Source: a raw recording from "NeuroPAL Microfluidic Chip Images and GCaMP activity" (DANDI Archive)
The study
The authors image the head neurons of young adult C. elegans held in a microfluidic chip and ask how activity across identified neurons represents chemical stimuli. The NeuroPAL colour code, recorded in a separate still image not shown here, lets neurons be identified.

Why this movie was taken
It is one worm (20190928_05, strain OH16230) of many recorded with the same three chemicals, whose order varies between worms. All neurons express nuclear GCaMP6s (grey; round spots are nuclei, brighter when calcium rises). 160 mM NaCl was given at 19.8 to 29.8 s, 2,3-pentanedione at 79.8 to 89.8 s and 2-butanone at 139.8 to 149.8 s. Spinning-disk confocal, 4 volumes a second; 3 are averaged per frame, so frames are about 0.75 s apart, from 0 to 179.2 s. One panel, a maximum projection of 21 planes 1.5 µm apart: nuclei at different depths can overlap. Pixels are 0.267 µm. Contrast is fixed (gamma 0.7); motion and bleaching are uncorrected. Fine specks behind the brain are probably autofluorescent gut granules. The picture may be rotated or mirrored, and no neuron is labelled. The clip was not chosen for its content.

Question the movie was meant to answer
Does calcium in any head neurons change with the salt or odour pulses, in which nuclei and when, and what changes occur outside the pulses?

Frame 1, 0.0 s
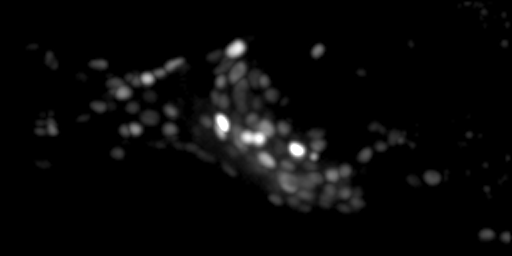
The head nervous system of this worm senses chemicals at the nose and turns them into decisions about movement. Amphid sensory neurons sit mostly in the lateral ganglia and send dendrites to the nose tip. Their axons enter the nerve ring, where interneurons such as AIB and AVA pass signals on to motor circuits. Many of these neurons use graded potentials, with calcium entering through voltage-gated channels. Nuclear GCaMP6s follows that calcium with some smoothing and delay.

The specks probably mark the gut end, so the nose should face the opposite way. The looser cluster toward the nose is then probably the anterior ganglion, separated from the denser ganglia behind it by a nucleus-poor gap where the nerve ring neuropil would lie.

In other work, salt steps drive ASEL and ASER in opposite directions, and AWC is inhibited by odours such as butanone and rebounds on their removal. The pulses therefore test both onset and offset responses.

No stimulus has yet arrived. Most nuclei are dim, while a few in the main ganglia, including an adjacent pair, are very bright. These may hold high resting or spontaneous calcium, or simply express more sensor; one frame cannot separate the two.

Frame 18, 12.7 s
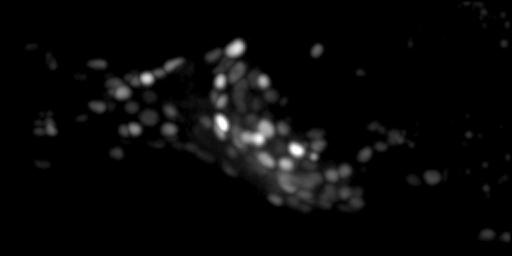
The brain begins to leave the state it opened in, about 8 s before the salt arrives, so the change comes from inside the network. Between about 10.5 and 12.7 s, two small nuclei on the nerve-ring side and one across from them jump together, and a round nucleus beside the bright central pair rises too. One nucleus further back, dim until 11.2 s, nearly triples, and one at the edge of the ganglia starts to brighten.

Other neurons lose calcium over the same 2 s. One member of the bright pair drops by about a quarter while its partner barely changes, so at least part of its earlier signal was calcium rather than sensor expression alone. A bright anterior-ganglion nucleus, which had climbed until 9.8 s, turns downward. The two brightest nuclei sit at the display ceiling, so an early fall in them would not show.

Rises beside falls argue against motion or a global brightness change. In other work, interneurons such as AVA, AIB and RIM are active in reversals, while RIB and AVB are active in forward runs [PMC8570696]. This may be a switch between two such groups, but no nucleus is identified.

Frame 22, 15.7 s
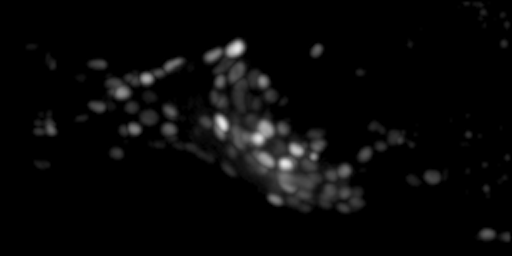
The network is changing state, and the transition itself is marked by a brief burst. The two small nerve-ring-side nuclei and the one across from them peak near 12.7 to 13.5 s and largely fade by 15.7 s. Voltage-gated calcium entry has probably stopped in them, with the fade set by calcium clearance and the slow unbinding of GCaMP6s.

The neurons that were brightest at the start also decline. The large nerve-ring-side nucleus, the posterior nucleus and one member of the central pair all fall from about 12 s, the posterior one by roughly 40% at 15.7 s. Others rise and hold: the nucleus beside the posterior one, now about four times its earlier level, one at the ganglion edge, and one at the opposite edge. These opposing changes rule out bleaching or focus drift.

In other work, reversal neurons hand over to turning and then forward neurons in a stereotyped order [PMC8570696]. A falling group, a short burst and a rising group fit that sequence, but identities are unknown. Salt, still 4 s away, will meet a network in transition.

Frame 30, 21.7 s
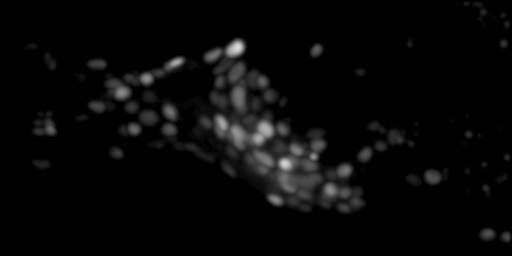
Salt reaches the nose at 19.8 s and several neurons change within 2 s, some up and at least one down. The large round nucleus beside the central pair is first and brightest: it jumps from about half its peak at 18.7 s to the peak at 20.2 s, then falls by a third by 21.7 s. It had been fluctuating since 12 s, so chance is possible. An elongated nucleus beside the central pair follows by 21.0 s, and a similar one in the ganglion across from it by 21.7 s. The lag could mean that the later cells are driven through the circuit.

A third elongated nucleus, nearly steady since the start, loses over a third of its signal between 20.2 and 21.7 s. In other work, rising NaCl excites ASEL, which inhibits AIB, while ASER and AIB calcium falls [PMC6333676]. The dimming cell would suit ASER or a neuron it drives, but it is not identified.

Other changes began before salt. The opening-state neurons keep fading, a nucleus far back rises from about 16.5 to 18 s, and an elongated one at the anterior ganglion's edge brightens from about 16.5 s.

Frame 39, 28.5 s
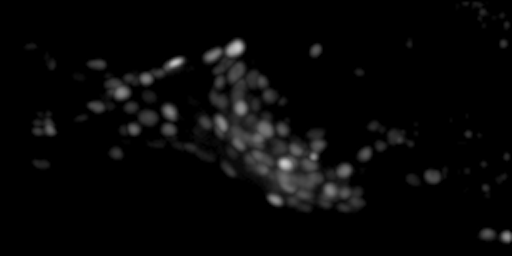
The salt-onset activity proves brief, while one neuron stays suppressed for as long as salt is present. The round nucleus is back below its pre-salt level by 25 s, and the two elongated nuclei fade mostly between 22.5 and 24.0 s. A rounder nucleus touching the end of one of them takes over: it appears by 22.5 s, peaks near 24 s and fades slowly after 25.5 s. A large anterior-ganglion nucleus also rises modestly, peaking near 24 s. This looks like a sequence, perhaps adaptation, inhibition or a handover, though no connection can be read here. In other work ASEL calcium also decays quickly after a salt upstep [PMC6333676], so short duration alone does not exclude a sensory cell.

The third elongated nucleus, which began dimming at onset, keeps falling to about a third of its earlier level by 25 to 27 s and stays there. Its calcium entry is probably held down by salt, directly or through an inhibitory input.

A nucleus far behind the ganglia begins to rise at about 23 s and triples by 28.5 s, and an anterior-ganglion one rises slowly. Salt could drive these, but their delay leaves them uncertain.

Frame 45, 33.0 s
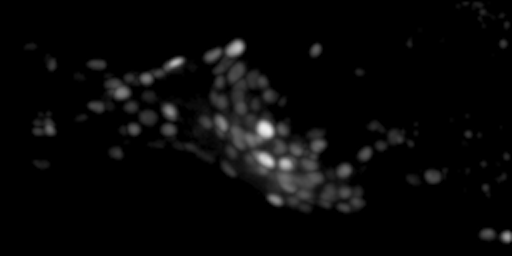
Salt removal at 29.8 s is followed at once by two neurons switching on, the clearest offset response so far. The elongated nucleus that salt had held down begins to recover by 30.0 s and by 33.0 s exceeds its pre-salt level by about half. The large round nucleus begins to rise in the same frame and has nearly tripled by 33.0 s. The elongated cell therefore falls while salt is present and overshoots when it leaves, whereas the round cell responded at both switches.

In other work, ASER gives a large, lasting response when NaCl falls, and AIB, which ASER excites, rises with it; both fall on an upstep [PMC6333676]. The elongated cell follows that pattern. Either nucleus could be sensory or one step downstream. The nearly simultaneous rise suggests a shared drive, or one exciting the other faster than these frames can resolve.

Other neurons fall. The rounder nucleus of the salt-period sequence keeps fading, and a posterior nucleus dims mostly between 28.5 and 30.7 s; both declines began before removal could act, so salt-off did not start them.

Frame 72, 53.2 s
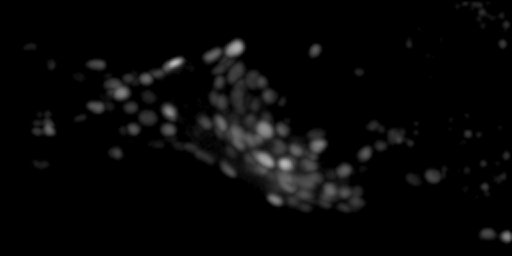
The large round neuron that switched on at salt removal now winds down slowly, so its calcium outlasts the stimulus change by many seconds. It stays strong through 36 s, then fades steadily to about half its peak by 53.2 s, while its elongated partner loses only about a third. The transition burst faded in about 3 s, so sensor unbinding alone cannot explain this decline; calcium entry is probably tapering as the cells adapt. In other work, ASER and AIB calcium after a salt downstep also decays slowly [PMC6333676]. The elongated cell, suppressed by salt before rising, fits that pattern better than the round cell, which had also fired at salt onset.

Other activity appears with no stimulus present. A small neuron beside the round one brightens by 39.7 s and is largely back down by 46.5 s, while its elongated neighbour rises and falls more slowly. A posterior neuron peaks near 37, 45 and 55 s and dims between, about every 8 to 10 s, suggesting a recurrent spontaneous rhythm. The anterior ganglion stays nearly level, which argues against bleaching as the main cause of the round cell's fade.

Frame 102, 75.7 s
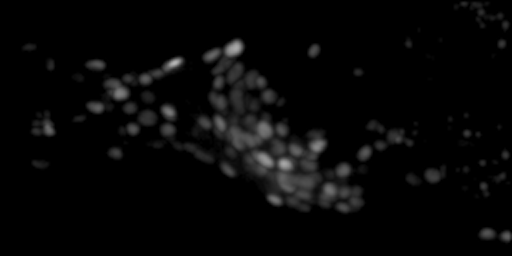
The brain is mostly quiet between stimuli, but one neuron fires a clear spontaneous calcium transient. A small nucleus on the nerve-ring side of the ganglia starts to brighten by 64.5 s, is strong from 66 to 69 s, and is nearly back to baseline by 75.7 s. A second nucleus just behind it brightens more weakly near 69 s and is down by 72.0 s. The same two rose together in the transition burst near 12.7 s, so their overlap now suggests coupling or shared input, though two events could still be chance. This time the large state neurons do not change, so the pair can fire without a state switch. With salt gone for over 30 s and pentanedione still to come, the drive is probably internal.

The posterior neuron keeps cycling, with peaks near 55, 63 and 77 s and troughs between. This strengthens the case for recurrent spontaneous activity, whether intrinsic or from the circuit.

The round cell now changes little, so its decay after salt removal has largely ended. Pentanedione at 79.8 s should meet a quieter network than salt did.

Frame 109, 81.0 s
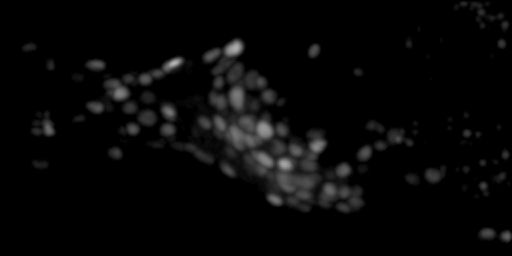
The worm's brain responds within about a second of pentanedione reaching the nose at 79.8 s, with one neuron leading and others following. The large round neuron in the main ganglia is nearly level until 79.5 s, jumps by 80.2 s, and is slightly dimmer but still high at 81.0 s. By then an elongated neuron across the ganglia, the one that lit second at salt onset, has tripled, and two nuclei on the nerve-ring side of the round cell brighten more weakly. This order suits a sensory or early-layer cell driving later ones, though separate inputs with different delays would look similar.

The round cell also spiked first at salt onset and rose again at salt removal. Responding at three successive switches weakens any reading of it as ASER and favours a broadly tuned cell, a shared interneuron or a reaction to fluid switching. In other work odour lowers AWC calcium [PMC3426523], so a rise at onset does not fit AWC.

The elongated neuron that salt suppressed starts to dim as these rise. The anterior ganglion is still level, arguing against motion.

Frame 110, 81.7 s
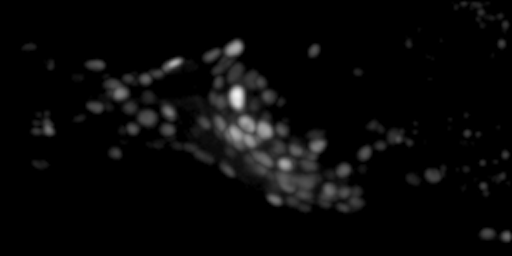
The pentanedione response is still growing about 2 s into the pulse, and it now includes both excitation and suppression. The elongated neuron across the ganglia climbs steeply between 81.0 and 81.7 s to become the brightest cell in the head. Three nuclei between it and the round cell rise together, and the one touching the round cell doubles. That cell was silent through salt, so it is the best candidate here for an odour-selective response. The round cell, after its first jump and a small dip, is rising again.

This tight cluster could be a few odour-sensing neurons with different kinetics, or partners recruited through the circuit. Nuclear calcium lag blurs the order. In other work, AWA depolarizes to related diketones such as diacetyl, so an AWA-like cell may be among them, but none is identified.

The elongated neuron just behind the cluster, already suppressed once by salt, has lost about a third of its signal within 2 s. A fall at odour onset would fit AWC [PMC3426523] or a cell that AWC drives. One large anterior-ganglion nucleus has nearly doubled, so the response already reaches beyond the main ganglia.

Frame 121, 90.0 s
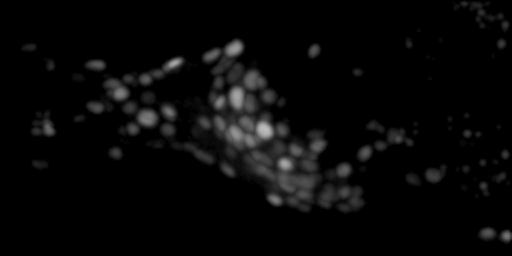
Pentanedione now engages the circuit in waves while the odour is still present. The elongated neuron, brightest near 82 s, fades to little over half by 90.0 s, and the nucleus touching the round cell declines too. This suggests adaptation or inhibition, since the stimulus has not fallen. The round cell stays raised throughout, peaking near 86 s, then gives a small new jump at 90.0 s, as removal takes effect.

The clearest sustained effect runs the other way. The elongated neuron that salt suppressed drops to about a third of its level by 85.5 s and stays there for the rest of the pulse.

The large anterior-ganglion nucleus keeps rising until about 85 s, more than fourfold, and stays high, while its neighbours barely change. A small cluster nucleus peaks near 87.0 s and then falls. The second of the two nerve-ring-side neurons that fired together near 69 s rises from about 85.5 s, this time without its partner. These delays suit downstream recruitment, though spontaneous activity could contribute.

Two nuclei behind the elongated neuron, flat until then, brighten between 88.5 and 90.0 s, around odour removal at 89.8 s. In other work AWC rebounds when odour is removed, so they are offset candidates, but this timing cannot exclude an earlier start.

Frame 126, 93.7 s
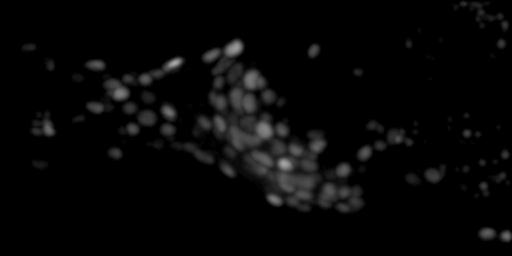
Removing pentanedione shuts down most of the responding circuit within about 3 s, so its late activity probably depended on odour-driven input. The large anterior-ganglion neuron fades mostly between 89.2 and 91.5 s. The elongated neuron, the nucleus touching the round cell and their small neighbours also fall, mostly by 92.2 s. Sensor unbinding would smooth even an abrupt stop in calcium entry, and active inhibition could also contribute. The elongated neuron was already declining before odour removal.

The round cell dims quickly until about 92.2 s, then nearly levels off. This contrasts with its slow decline after salt removal, as expected if odour ending withdraws its excitation whereas salt ending had triggered it.

The elongated neuron suppressed by the odour begins to recover at about 91 s, but only slowly and without the overshoot it showed after salt. Release from suppression is therefore shared, while the rebound depends on the stimulus or on network state.

The two neurons behind the brighter elongated one instead gain calcium, to about three times baseline by 91.5 to 93.0 s. AWC-like disinhibition is one possibility, but unknown identities leave it open. Steady neighbours argue against a global dimming.

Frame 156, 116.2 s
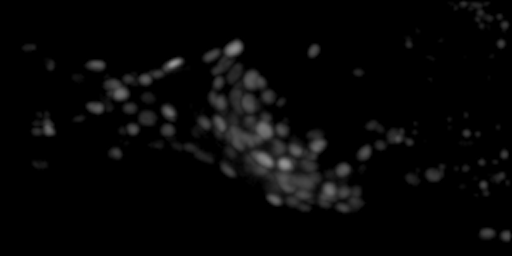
With pentanedione gone, the brain returns to internally generated activity, and one earlier spontaneous event repeats. The small nerve-ring-side nucleus is bright from about 104 to 108 s and back down by 112.5 s, with the nucleus just behind it rising more weakly alongside. They also rose together near 12.7 and 69 s, which makes coupling or shared input likelier than chance. The link is not fixed, however, because the second rose alone late in the pentanedione pulse.

The two offset candidates lose calcium by about 98 s, rise together again near 101 to 102 s, fall by 108 s and return by about 115 s. Both were flat before pentanedione. The repeated joint rises without a stimulus weaken a simple odour-off reading and suggest that they share an input.

The elongated neuron that both stimuli suppressed climbs from about 91 to 101 s, close to its level before the odour, and stays there. This is a slow recovery rather than a new activation. The posterior neuron peaks at 96 s, falls silent from about 101 to 109 s, then is bright again at 116.2 s, so its cycling has become slower and less regular. The round cell stays nearly level.

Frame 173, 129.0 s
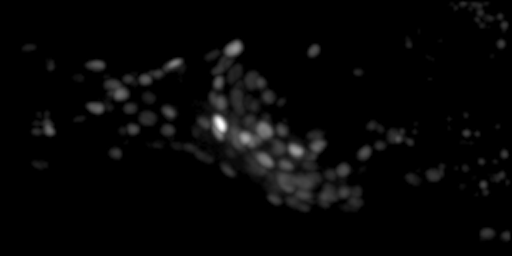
The network switches state on its own about 11 s before butanone, reversing the change that began near 11 s. The neurons that had been bright at the start come back: the large nucleus on the nerve-ring side is dim through 126.7 s and the brightest in the head at 129.0 s, and one of the central pair and the posterior nucleus rise strongly with it. The group that had taken over goes down. The nucleus beside the posterior one starts dimming near 126.7 s, just before the others rise, and has nearly halved by 129.0 s. Those at the two edges of the ganglia and the elongated one at the anterior ganglion's edge also dim.

Such opposing changes, now seen in both directions, support two competing groups, as reported for reversal and forward neurons in other work [PMC8570696], though identities are unknown here. The small nerve-ring-side neuron that burst at the first switch rises only weakly, so the two transitions are not mirror images.

Before this switch, one large nucleus among the possible pentanedione-offset cells fades again by 120.7 s. The posterior cycling neuron is low near 120 s, up at 123 s and low by 126.7 s.

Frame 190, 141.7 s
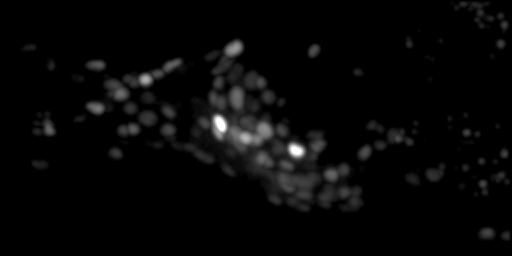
The switch becomes a sustained state, so butanone at 139.8 s reaches an already active network. The nerve-ring-side nucleus stays very bright to 141.7 s. The posterior one keeps climbing to about 133.5 s and holds, while the central one peaks near 131 to 133 s and fades slowly. Its partner and an anterior-ganglion nucleus, both bright in the opening state, begin to climb between about 131 and 138 s, so butanone did not start them. The opening group is therefore reassembling in stages. Continued calcium entry, perhaps from mutual excitation, probably keeps it active. The posterior cycling neuron, by contrast, has stopped.

Butanone nevertheless evokes a familiar sequence. The round cell jumps by about 40% at 140.2 s, one elongated nucleus beside the central pair begins to brighten by 141.0 s, and the elongated one in the ganglion across, dim through 141.0 s, triples by 141.7 s. The elongated neuron that salt and pentanedione suppressed has lost about a quarter of its signal. All three chemicals thus share an onset pattern, which could come from shared circuit input or a reaction to fluid switching.

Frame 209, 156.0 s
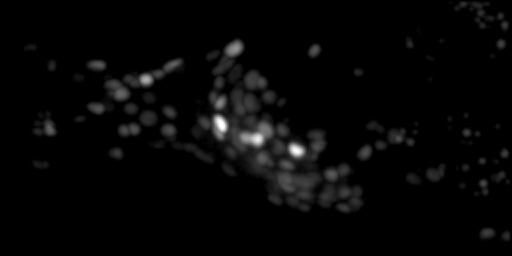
The reassembled state outlasts butanone, while the neurons around it respond with different time courses. The nerve-ring-side and posterior nuclei stay very bright through 156.0 s, so the odour, removed at 149.8 s, does not end whatever sustains their calcium entry. The elongated neuron across the ganglia fades mostly by 145 s, with butanone still present, as it did in salt. The elongated one beside the central pair behaves differently: it reaches a plateau by about 144 s, holds it until removal, and falls by more than half by 153 s. It follows the pulse best and is the strongest butanone candidate.

The neuron that salt and pentanedione suppressed falls by about 40% in all, and stays low after removal. Its lack of rebound argues against a simple AWC-like offset response, though the active state may be holding it down.

A rounder neuron at the fading elongated one's end is dim at 148.5 s, bright at 151.5 s and fading by 153.7 s. It may be the cell that followed salt onset, but here it is an offset candidate. The second member of the central pair, climbing since before butanone, accelerates after 150 s to rejoin the active group. A small nerve-ring-side neuron brightens only from 153.7 s, perhaps spontaneously.

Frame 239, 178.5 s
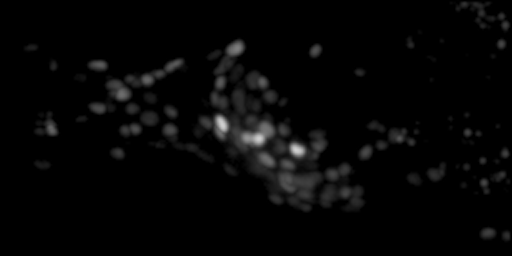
The active state begun near 128 s is still on when the recording nears its end, nearly 30 s after butanone left, though weaker. The nerve-ring-side and posterior nuclei fade by about a third to a half until about 174 s, then recover slightly by 178.5 s, so the state is fluctuating and not simply ending. Steadier neighbours make bleaching alone unlikely. Both members of the central pair remain active, so most of the group seen at the start is on again. The anterior-ganglion neuron active before butanone declines, mostly by 171 s.

Around this state, other neurons follow their own timing. Of the two nerve-ring-side neurons that earlier fired together, the second drops by 163.5 s while the first is brightening; the second partly recovers near 167 s and is low again by 178.5 s, when the first is rising. This alternation shows that they are not firmly locked together, and inhibition could contribute. The neuron suppressed at butanone onset recovers slowly from about 163 to 172 s.

The two pentanedione-offset candidates rise together once more, peaking near 169.5 s, then drop. With no stimulus present, this is probably internally driven.

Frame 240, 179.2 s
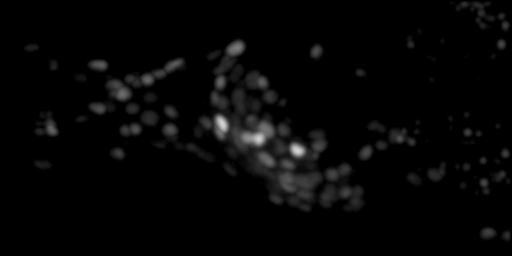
The network does not visibly change in this last 0.75 s. The nerve-ring-side and posterior neurons hold their calcium, so the state begun near 128 s has lasted about 50 s and the recording ends before it resolves. The posterior cycling neuron has been silent throughout this state.

Over the whole recording, pentanedione gave the strongest response: several neurons rose within about 2 s of onset, and most fell within about 3 s of removal. Salt and butanone recruited part of the same set more weakly. At each onset the round cell jumped first, two elongated neurons and a large anterior-ganglion one followed, and one elongated neuron fell. Only after salt did that last neuron overshoot, together with the round cell. A shared set suggests a shared drive, which could be broad chemosensation, common interneurons or fluid switching, while the nucleus touching the round cell was nearly selective for pentanedione.

The two state switches and the cycling outside the pulses show strong internal drive, so repeated trials and NeuroPAL identities are needed to separate sensory responses from chance.

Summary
Nose chemosensory neurons pass graded signals through the nerve ring to interneurons and motor circuits, and nuclear GCaMP6s reports the resulting calcium with some lag. In this worm, chemical drive acts on a network that also changes state by itself. A nerve-ring-side nucleus, a central pair and a posterior nucleus are active at the start. From about 11 to 15 s a second group, including a nucleus beside the posterior one and cells at the ganglion edges, replaces them, with a short burst in three small neurons at the handover. Near 127 to 129 s the first group returns as the second falls, and it is still active, though weaker, at 179.2 s. Neither switch falls within a pulse.

On this background all three chemicals recruit a shared set. A round neuron jumps within about a second of each onset, two elongated neurons and a large anterior-ganglion one follow, and another elongated neuron is suppressed. Pentanedione drives the set most strongly. After salt, the suppressed neuron overshoots together with the round one; after pentanedione it recovers slowly, and after butanone it stays low for over 10 s.

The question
Yes, calcium in several nuclei changes with the pulses, though causation rests on single trials. With salt, the round nucleus peaks at 20.2 s, two elongated nuclei at about 21.7 s and a rounder one near 24 s; one elongated nucleus falls to about a third, then rises with the round one from 30.0 s. With pentanedione, the round nucleus rises by 80.2 s, an elongated one, several small neighbours and an anterior-ganglion nucleus by 81.7 s, and most fall by 93.0 s; the same elongated nucleus is suppressed until about 91 s. With butanone, the round nucleus rises at 140.2 s, one elongated nucleus briefly at 141.7 s and one for the whole pulse; the suppressed one falls again, and a rounder one rises at 151.5 s. Outside the pulses there are two opposite state switches, joint transients in small neurons, and a posterior neuron that cycles about every 8 to 10 s at first, then less regularly, until about 126 s. There is no fluid-switch control and no identities here.

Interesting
1. Two neuronal groups alternate: one is high until about 12 s and again from 128 s, the other in between, with opposite changes at both switches. They could be reversal-like and forward-like motor states, as described in other work [PMC8570696]. I am sure of the opposition, but unsure of its meaning. NeuroPAL identities and silencing AVA or RIM would test it.

2. One elongated neuron is suppressed by all three chemicals but overshoots only after salt. ASER and AIB fall when NaCl rises and respond when it drops [PMC6333676], while odour lowers AWC calcium [PMC3426523], so this may be AWC, or an interneuron such as AIB that pools these inputs. Two of four other worms examined also have a nucleus that falls in all three pulses, one with a different stimulus order. My confidence in the suppression is high, in any identity low. NeuroPAL, and *unc-13* mutants lacking synaptic release, would separate a sensory from a downstream cell.

3. The round neuron changes quickly at both onset and removal of every chemical, strongly for salt and weakly for butanone. It may be broadly tuned, a shared interneuron or a detector of flow change. No nucleus measured in the four other worms jumped at all six switches, which argues weakly against a general flow response. My confidence is moderate. Buffer-to-buffer switches and repeated shuffled pulses would test it.

